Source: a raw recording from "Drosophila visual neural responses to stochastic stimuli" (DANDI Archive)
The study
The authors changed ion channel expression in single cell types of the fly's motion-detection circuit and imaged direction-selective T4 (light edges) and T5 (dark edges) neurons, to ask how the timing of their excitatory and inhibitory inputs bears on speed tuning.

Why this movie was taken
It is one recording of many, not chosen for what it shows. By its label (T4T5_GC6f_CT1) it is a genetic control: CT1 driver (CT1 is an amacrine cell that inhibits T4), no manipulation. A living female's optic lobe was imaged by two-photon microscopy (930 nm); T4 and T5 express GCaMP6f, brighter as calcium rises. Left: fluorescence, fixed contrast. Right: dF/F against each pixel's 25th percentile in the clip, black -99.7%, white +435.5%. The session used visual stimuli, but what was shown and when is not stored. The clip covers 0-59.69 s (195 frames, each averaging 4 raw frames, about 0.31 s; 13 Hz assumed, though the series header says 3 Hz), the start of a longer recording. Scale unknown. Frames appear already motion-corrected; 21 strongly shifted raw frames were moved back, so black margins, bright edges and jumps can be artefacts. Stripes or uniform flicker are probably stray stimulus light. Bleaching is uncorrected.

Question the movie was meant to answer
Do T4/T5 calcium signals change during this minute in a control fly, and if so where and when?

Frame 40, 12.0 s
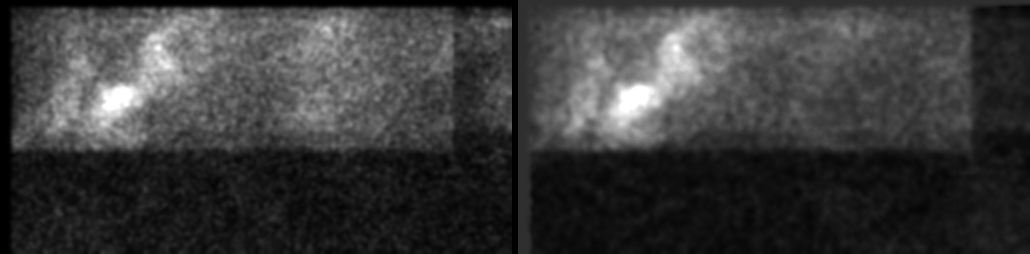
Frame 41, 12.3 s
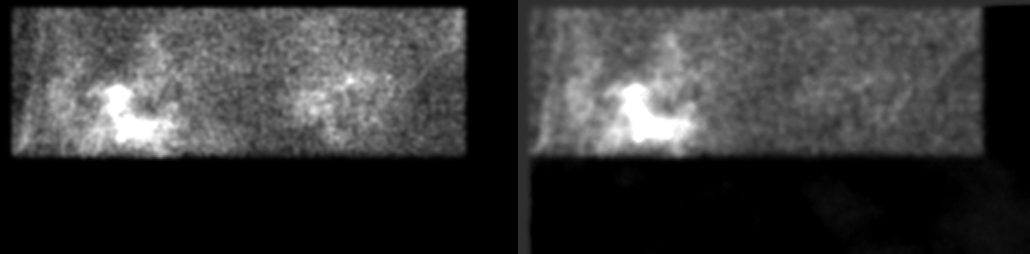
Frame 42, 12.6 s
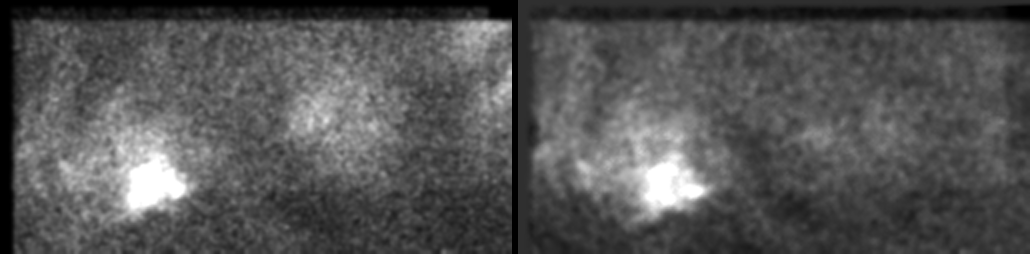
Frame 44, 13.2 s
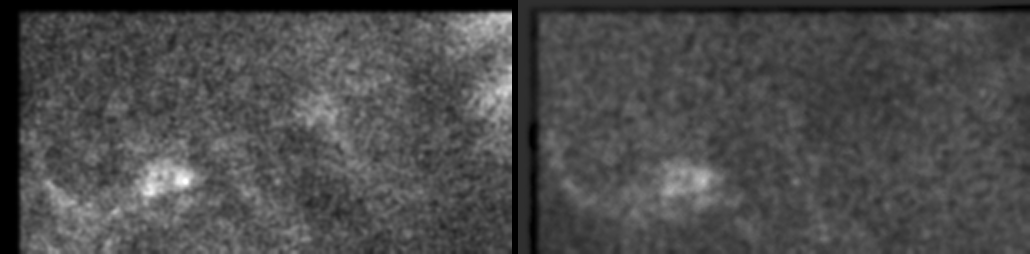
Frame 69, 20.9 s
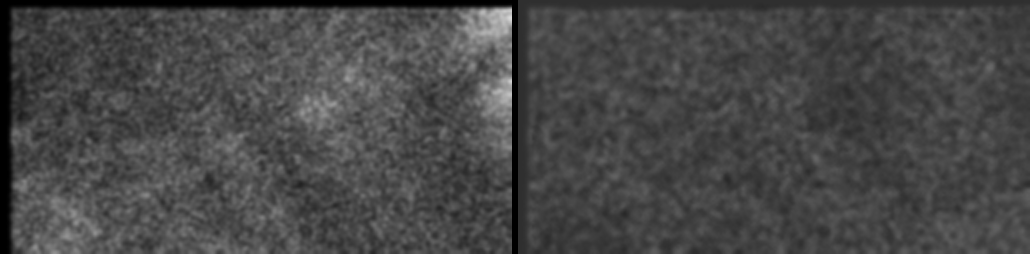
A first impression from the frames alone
Opposite-direction waves appear to follow two curved, roughly parallel tracks set side by side. Seen: wave 1 enters at the far margin, bows toward the side margin and ends deep in the neuropil, and wave 2 ends in the same region. Wave 3 takes a similarly bowed path the other way, but at comparable depth its core lies nearer the original cluster (34.5 s against 12.3-12.6 s). The notes report higher map overlap for same-direction waves (0.49 and 0.58) than for opposite ones (0.31 or less). Known: T4 and T5 cells with opposite preferred directions end in adjacent, stacked lobula plate layers. Inference: the two tracks may be two such layers seen functionally in one plane, with light- and dark-edge responses sharing a layer. The wave 3 tail at 34.5 s overlaps the end of wave 1, so the separation is incomplete, and some positions come from restored frames.

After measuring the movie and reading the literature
Opposite motion directions light up neighbouring brain bands
In this fly, two calcium waves travelling one way filled one strip of brain tissue and two travelling the other way filled the strip beside it, as would be expected if the strips are two of the fly's already known motion-direction layers.

The tests that would prove the layer reading cannot be run here: there is no layer marker, no stimulus log, and only one presentation per direction and polarity. What can be tested is whether waves in opposite directions use different tissue.

They do, incompletely. Four of four waves in this fly fit the pattern: two travel down the picture in a left-hand strip, two travel up in a strip to its right. The mean sideways offset is 57 px for one opposite pair and 74 px for the other, while residual tissue shifts are at most 8 px. Same-direction maps correlate at 0.45 and 0.51, opposite ones at 0.30 or less. Direction preference from the first wave of each direction predicts that from the second pixel by pixel (r 0.74, shift-null 0.30).

Several measurements go against a clean story. Removing every frame touched by restoration lowers r to 0.39, still above its null of 0.27. A control index for polarity is also spatially consistent (r 0.46), and the alternative direction pairing reaches only 0.38. Most active pixels (65%) have weak preference, and single rows overlap. Frame restoration, four-frame averaging and smoothing could thus blur or exaggerate the separation, but are unlikely to create it. Clipping to one minute confounds direction with time. A lasting depth change is unlikely, since quiet structure before and after matches at 0.978-0.985.

Across other flies, 4 of 5 pass the direction-index test; under a stricter correlation rule 3 of 5 pass, and bands are visible by eye in 3 of 5. The clear failure, rec_15982527, is heavily disturbed by motion.

Stray background rises across waves 1 and 3 and falls across 2 and 4 in 4 of 6 flies, suggesting light edges (T4) and dark edges (T5) respectively. One further fly fits for three waves and one does not fit. Polarity therefore remains an inference.

The likeliest explanation, about 82%, is the first reader's: two adjacent, oppositely tuned lobula plate layers, each shared by T4 and T5. It agrees with established anatomy. Other compartments and motion artefacts remain possible.

The biology is already known. Layered, opposite tuning was mapped in T4/T5 terminals with the same indicator and with ON and OFF edges, sublayer activation with gratings, and edge sweeps are used to find terminals at the start of recordings. Nothing new is left beyond another example. The source paper could not be opened.

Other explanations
(1) Motion or restoration artefact, about 4%: residual shifts up to 8 px against mean offsets of 57-74 px; the separation survives dropping all restored frames but is weaker (r 0.39). (2) Change of imaging depth between the first and second pair, about 3%: direction and time are confounded, but quiet structure before and after correlates at 0.978-0.985 with zero shift. Brief depth change during a wave is untested. (3) Other T4/T5 compartments (medulla or lobula dendrites, axon bundles), about 7%: some responses in other flies follow fibre bundles; intermixed dendrites should not form direction bands (established knowledge). (4) Retinotopic delay or different visual regions stimulated by the reversed sweeps, about 2%: delay spreads activity along the path, not sideways. The polarity control above null (r 0.46) shows that strength and extent also differ between waves within a direction. Remainder, about 2%: unlisted causes.

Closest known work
Nearest opened: PMC8769539: GCaMP6f in T4/T5 terminals, ON and OFF edges, layers A-D, opposite tuning in adjacent layers, 14 flies. Same phenomenon, with known stimuli and many cells; here one unlabelled minute per fly. Nothing is left as new beyond this being another example. PMC5047565 (opened): T4/T5 terminals activate specific sublayers for four cardinal directions, with gratings. PMC13211874 (opened): edges in four directions shown at the start of recordings to identify terminals. PMC5582866 (opened): T4 and T5 of one preferred direction share a layer, citing Maisak 2013. PMC6361130, PMC5997761: abstracts only, layer anatomy and development.

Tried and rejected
Realignment did not remove the offset. Dropping restored frames weakened but did not remove it. Cluster-plus-edge registration was rejected in cropped frames, where the right edge is lost. Wave 4 row centres near y 196-228 are unreliable because of bottom-left signal. My first statement that stray-light phase matched in all six flies was withdrawn after measurement: 4 of 6. The claim that dropping restored frames strengthens the result was withdrawn: it depends on which frames are dropped. Edge speed was not inferred, as screen geometry is unknown.

